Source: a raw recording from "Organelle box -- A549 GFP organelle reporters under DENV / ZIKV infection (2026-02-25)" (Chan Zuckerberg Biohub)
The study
Live A549 human lung adenocarcinoma cells, each well carrying one GFP-tagged organelle marker (EDC4, MAP1LC3B, NCLN, ATP1B3 or GOLGA2), were imaged in 3D every 6 h on a spinning-disk confocal in two uninfected wells, a dengue virus well and a Zika virus well.

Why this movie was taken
It is one field of a systematic collection comparing organelles across these conditions, not chosen for what it shows. This is well C3, dengue virus added. Left: GFP-tagged NCLN, an endoplasmic reticulum marker, as a maximum projection that may not span the whole cell depth (gamma 0.7, fixed contrast; brightest parts can saturate). Right: the same field in label-free phase, one plane, reconstructed from brightfield. 0.352 µm per pixel; fluorescence is reduced in size. Only 4 frames, at 0, 6, 12 and 18 h after the first frame; filming began a few hours after virus was added, exact delay and dose not given. No channel reports which cells are infected. Cells may move, divide or detach unseen between frames. Bleaching, drift and focus are not corrected. Fields of one well may overlap and are not independent replicates.

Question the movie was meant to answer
Over 18 h in a dengue-virus-treated well, do the ER marker's distribution or brightness, or the cells' shape, number or condition, change, and if so when and in which cells?

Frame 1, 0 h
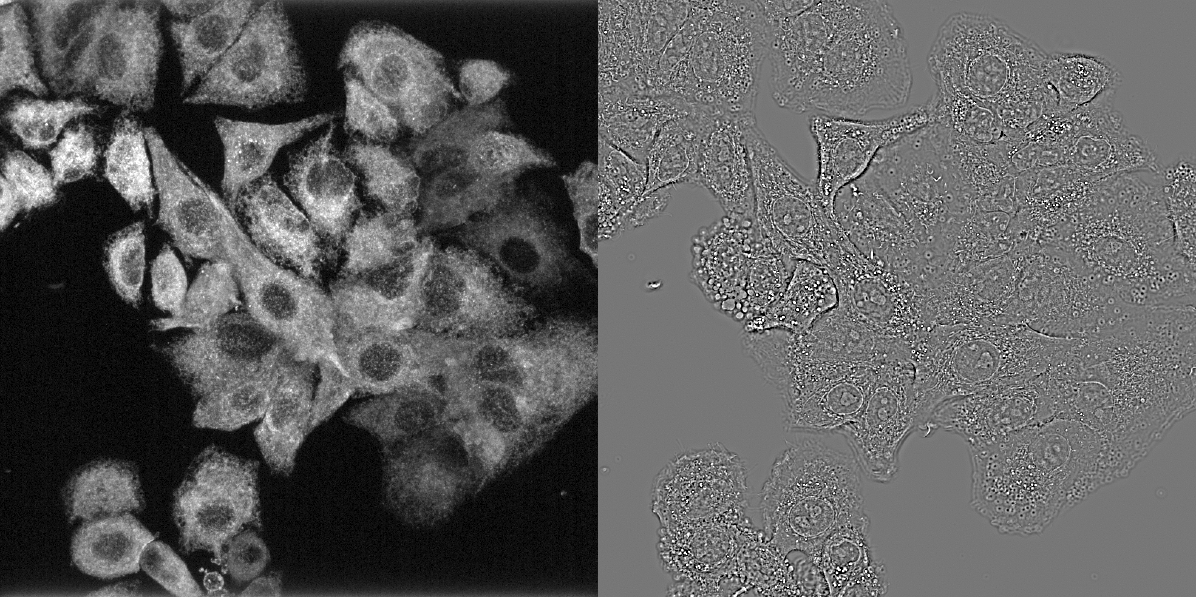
These A549 lung epithelial cells carry GFP on NCLN (nicalin), an ER membrane protein that, in other work, belongs to a translocon-associated complex for multi-span membrane proteins [PMC7505659]. Dengue depends on this organelle: its genome is translated into one polyprotein threaded through the ER membrane, and infected cells in other work concentrate ER into perinuclear replication compartments [PMC10754076]. The experiment asks whether such remodelling, or cell damage, becomes visible here.

At this point, a few hours after virus addition, most cells look intact. They spread in cohesive islands with flat, thin margins, and NCLN fills the cytoplasm as a fine, grainy meshwork, thinning toward the edges and leaving the nuclei darker. The weak speckle over nuclei is probably ER above or below them, collapsed by projection. NCLN brightness already differs widely between neighbours, probably reflecting expression level and cell thickness, so a bright cell cannot be taken as infected.

A few small cells at the island's left edge are compact and, in phase, crowded with large round vesicles or blebs. Uninfected fields of this experiment contain cells just like them at this time, so they are more likely poorly spread cells than early virus damage. In the lower-left group, a small NCLN-ringed body with satellite fragments is probably a piece of a dead cell, so some death already belongs to the baseline.

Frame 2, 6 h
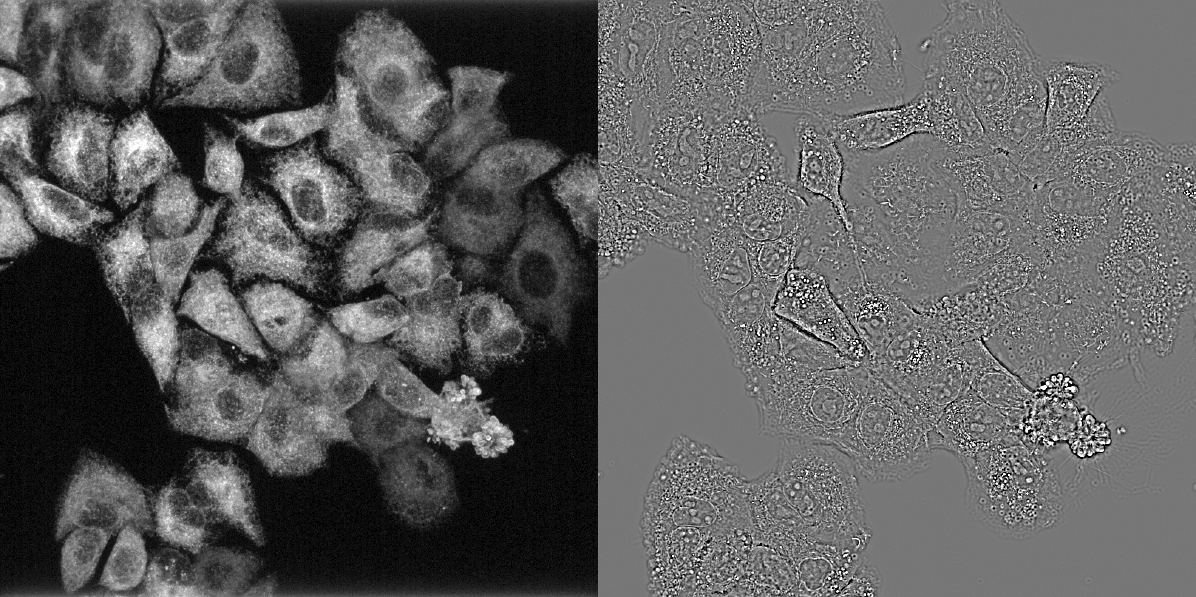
One cell at the lower right of the island is now breaking down. It has shrunk into clusters of large blebs that are strongly refractile in phase and filled with NCLN, so ER-containing cytoplasm is being pushed out as the cell body contracts. This resembles apoptotic blebbing. The broad, thin cells that spread over this corner earlier no longer cover it: they have retracted, moved or been lost. Infection could kill a cell this way, but so could sporadic death in culture.

Most other cells remain healthy and motile. They have closed gaps on the left side. In the lower-left group, two adjoining cells with neighbouring nuclei lie where one broad, single-nucleus cell lay, probably a recent division; two small matched cells beside them could also be daughters, though two similar cells were already there. The vesicle-crowded cluster at the left edge has dispersed: flatter cells lie there now, but a thick, vesicle-laden cell with the same refractile outline persists, probably one of its members. This crowding is therefore not a quick prelude to death.

NCLN still forms a reticulum, but more cells concentrate it beside the nucleus: such dense patches cover roughly twice the share of living-cell area they did at 0 h, while uninfected fields change much less over this interval. Some cells already showed the pattern at 0 h and cell shape affects it, so this could be early ER reorganisation but does not establish a viral cause.

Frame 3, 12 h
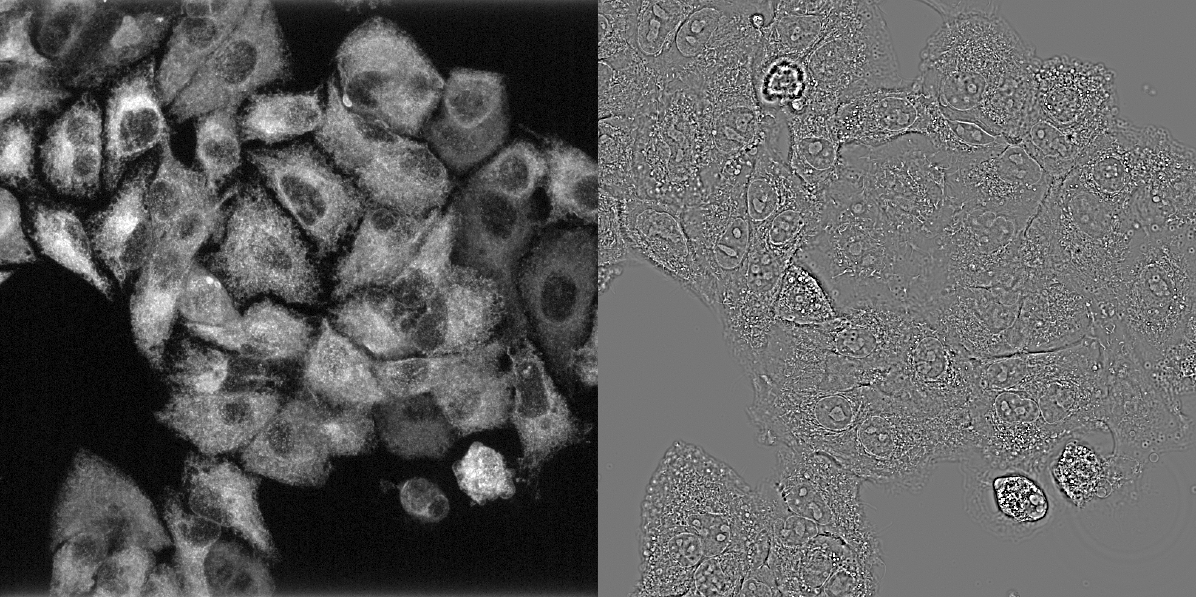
Cell death stays confined to a few cells while most of the epithelium keeps moving and spreading. At the lower right, the blebbing cell's place is now taken by a compact, granular body that is bright with NCLN, probably the same cell after its blebs collapsed, with its ER packed into a smaller volume. Beside it, a dimmer rounded cell is strongly refractile and has a small fragment nearby; it is probably the low-NCLN cell that was spread there at 6 h. Mitotic rounding is less likely but cannot be excluded. A refractile body has also appeared among the upper-left cells without a matching NCLN signal, so it may be a dead cell or debris lying above the projected depth.

Living cells have advanced into the lower-right gap. NCLN remains reticular, with juxtanuclear enrichment stronger in some cells. One persistently thick, vesicle-rich cell in the left-centre has contracted and gained a few bright NCLN-positive spots, which suggests local ER reorganisation or stress. None of this identifies infected cells.

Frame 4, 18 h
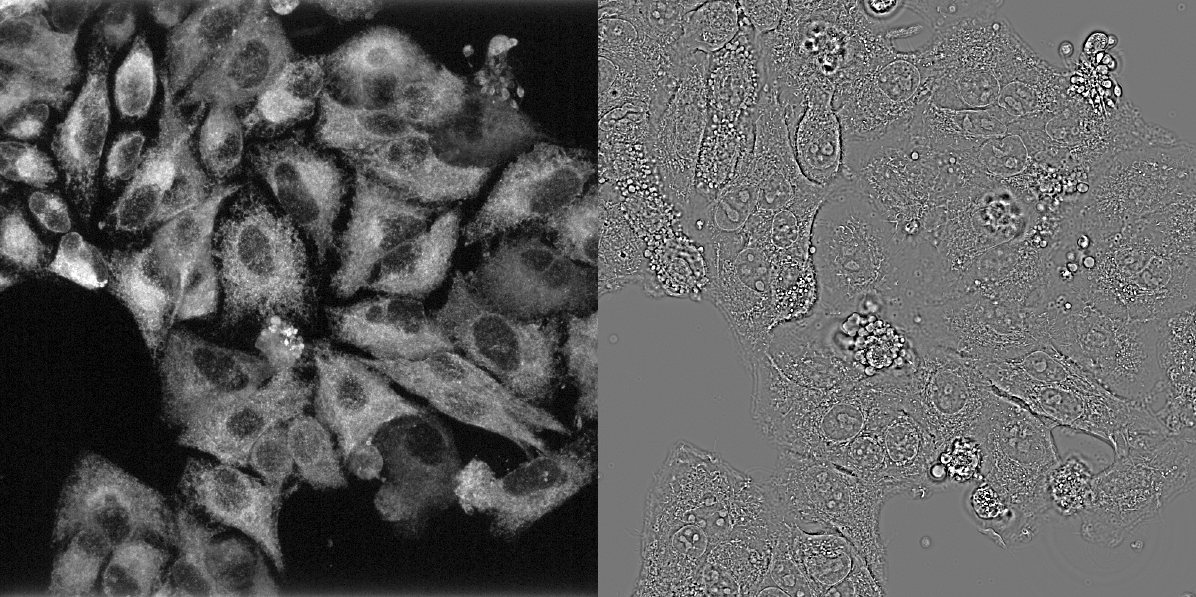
Cell damage is now appearing at about seven separate sites, against three at 12 h. In the left-centre, a shrunken, blebbed body with bright NCLN granules has appeared, as if its ER were fragmenting or condensing in late apoptosis. It lies about where the thick cell's flat neighbour was, while a vesicle-laden cell resembling the thick one still stands nearby, so the neighbour is the likelier source, although the thick cell's NCLN spots at 12 h keep it a candidate. At the upper-right margin, a cluster of NCLN-containing fragments replaces a compact, vesicle-dense cell, and its dimmer neighbour stays spread. Round bodies and fragments with little NCLN also lie over flat cells in the right-centre. At the lower right, the dim rounded cell is no longer recognisable and smaller refractile bodies lie nearby, so death rather than mitosis is now more likely.

Along the left edge, several cells are compact, with NCLN gathered into a cap beside the nucleus and a thin perinuclear rim. Dengue-induced ER concentration could do this, but so could contraction, stress or crowding. The round vesicles crowding these cells in phase are weak evidence, because uninfected cells show them too. Across the field, dense NCLN patches hold near their 6 h share. Most other cells keep a spread reticulum, and neighbours still cover much of the island.

Uninfected fields at this time show at most about one such dead site each. That fits an effect of infection, yet in other work A549 cells, all infected, showed no obvious damage at 28 h [PMC3966871]. Without an infection marker, the cause remains open.

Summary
NCLN-GFP marks the ER, the membrane on which dengue makes its polyprotein and, in other work, builds perinuclear replication compartments [PMC10754076]. At 0 h most A549 cells were spread in cohesive islands with a fine ER meshwork and widely differing NCLN levels; a few left-edge cells were packed with vesicles, as some uninfected cells also are. By 6 h that cluster had dispersed, cells had closed nearby gaps, more cells held dense NCLN beside the nucleus, and one cell at the lower right was blebbing in an apoptosis-like way, its blebs filled with NCLN. By 12 h its probable remnant was a compact, NCLN-bright body, and a dim neighbour had rounded. Living cells moved into the space. By 18 h, fragments and shrunken bodies lay at about seven sites, including one in the left-centre with bright NCLN granules, and some left-edge cells had compacted NCLN. Most cells still kept a spread reticulum. Scattered death therefore increased within an island that stayed motile and largely continuous.

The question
The movie answers this partly. Dying cells changed clearly: NCLN filled blebs at 6 h, condensed at 12 h, and appeared as granules in the left-centre body at 18 h. In living cells, dense, mostly juxtanuclear NCLN patches roughly doubled their share of cell area between 0 and 6 h and then stayed near that level. Two other fields of this well also rose; three uninfected fields ended lower, one of them close. Mean NCLN intensity over cells fell about 13% in 18 h, against 4–10% in the uninfected fields, so bleaching or thinning can explain most of it and there is no marked brightening. Dead sites rose from one at 6 h to three at 12 h and about seven at 18 h, against at most about one per uninfected field at 18 h. Cell-covered area still grew, from 65% to 75% of the field; the uninfected fields started emptier and gained 22–25 points. Live cell number cannot be tracked reliably, because cells move and divide between frames. These contrasts fit a dengue effect, but they come from a single infected well with non-independent fields and no infection marker, so no individual cell's change can be assigned to dengue.

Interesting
1. Dying cells may be engulfed by neighbours. At 18 h, round vesicular bodies overlie flat cells without matching bright NCLN; at 12 h one similar body did too. Airway epithelial cells can ingest apoptotic cells in other work [PMC7448217], but bodies resting on top are equally plausible (low confidence). Full z-stacks with a membrane dye and a lysosomal pH sensor would distinguish them.

2. Dead-cell remnants keep their ER marker. The lower-right body remains NCLN-bright at 12 and 18 h, so membrane-bound GFP probably outlasts cell breakdown and could inflate whole-field brightness (moderate confidence; identity is inferred across gaps). Frequent imaging with annexin V and a dead-cell dye would test this.

3. Division may continue while neighbours die. Two adjoining cells replace one single-nucleus cell in the lower-left group by 6 h, and a small pair appears near the island's lower edge at 18 h, suggesting recent daughters (moderate to low confidence; movement could also bring cells together). A histone reporter imaged every few minutes, then viral-antigen staining, would show whether infected or only uninfected cells divide.

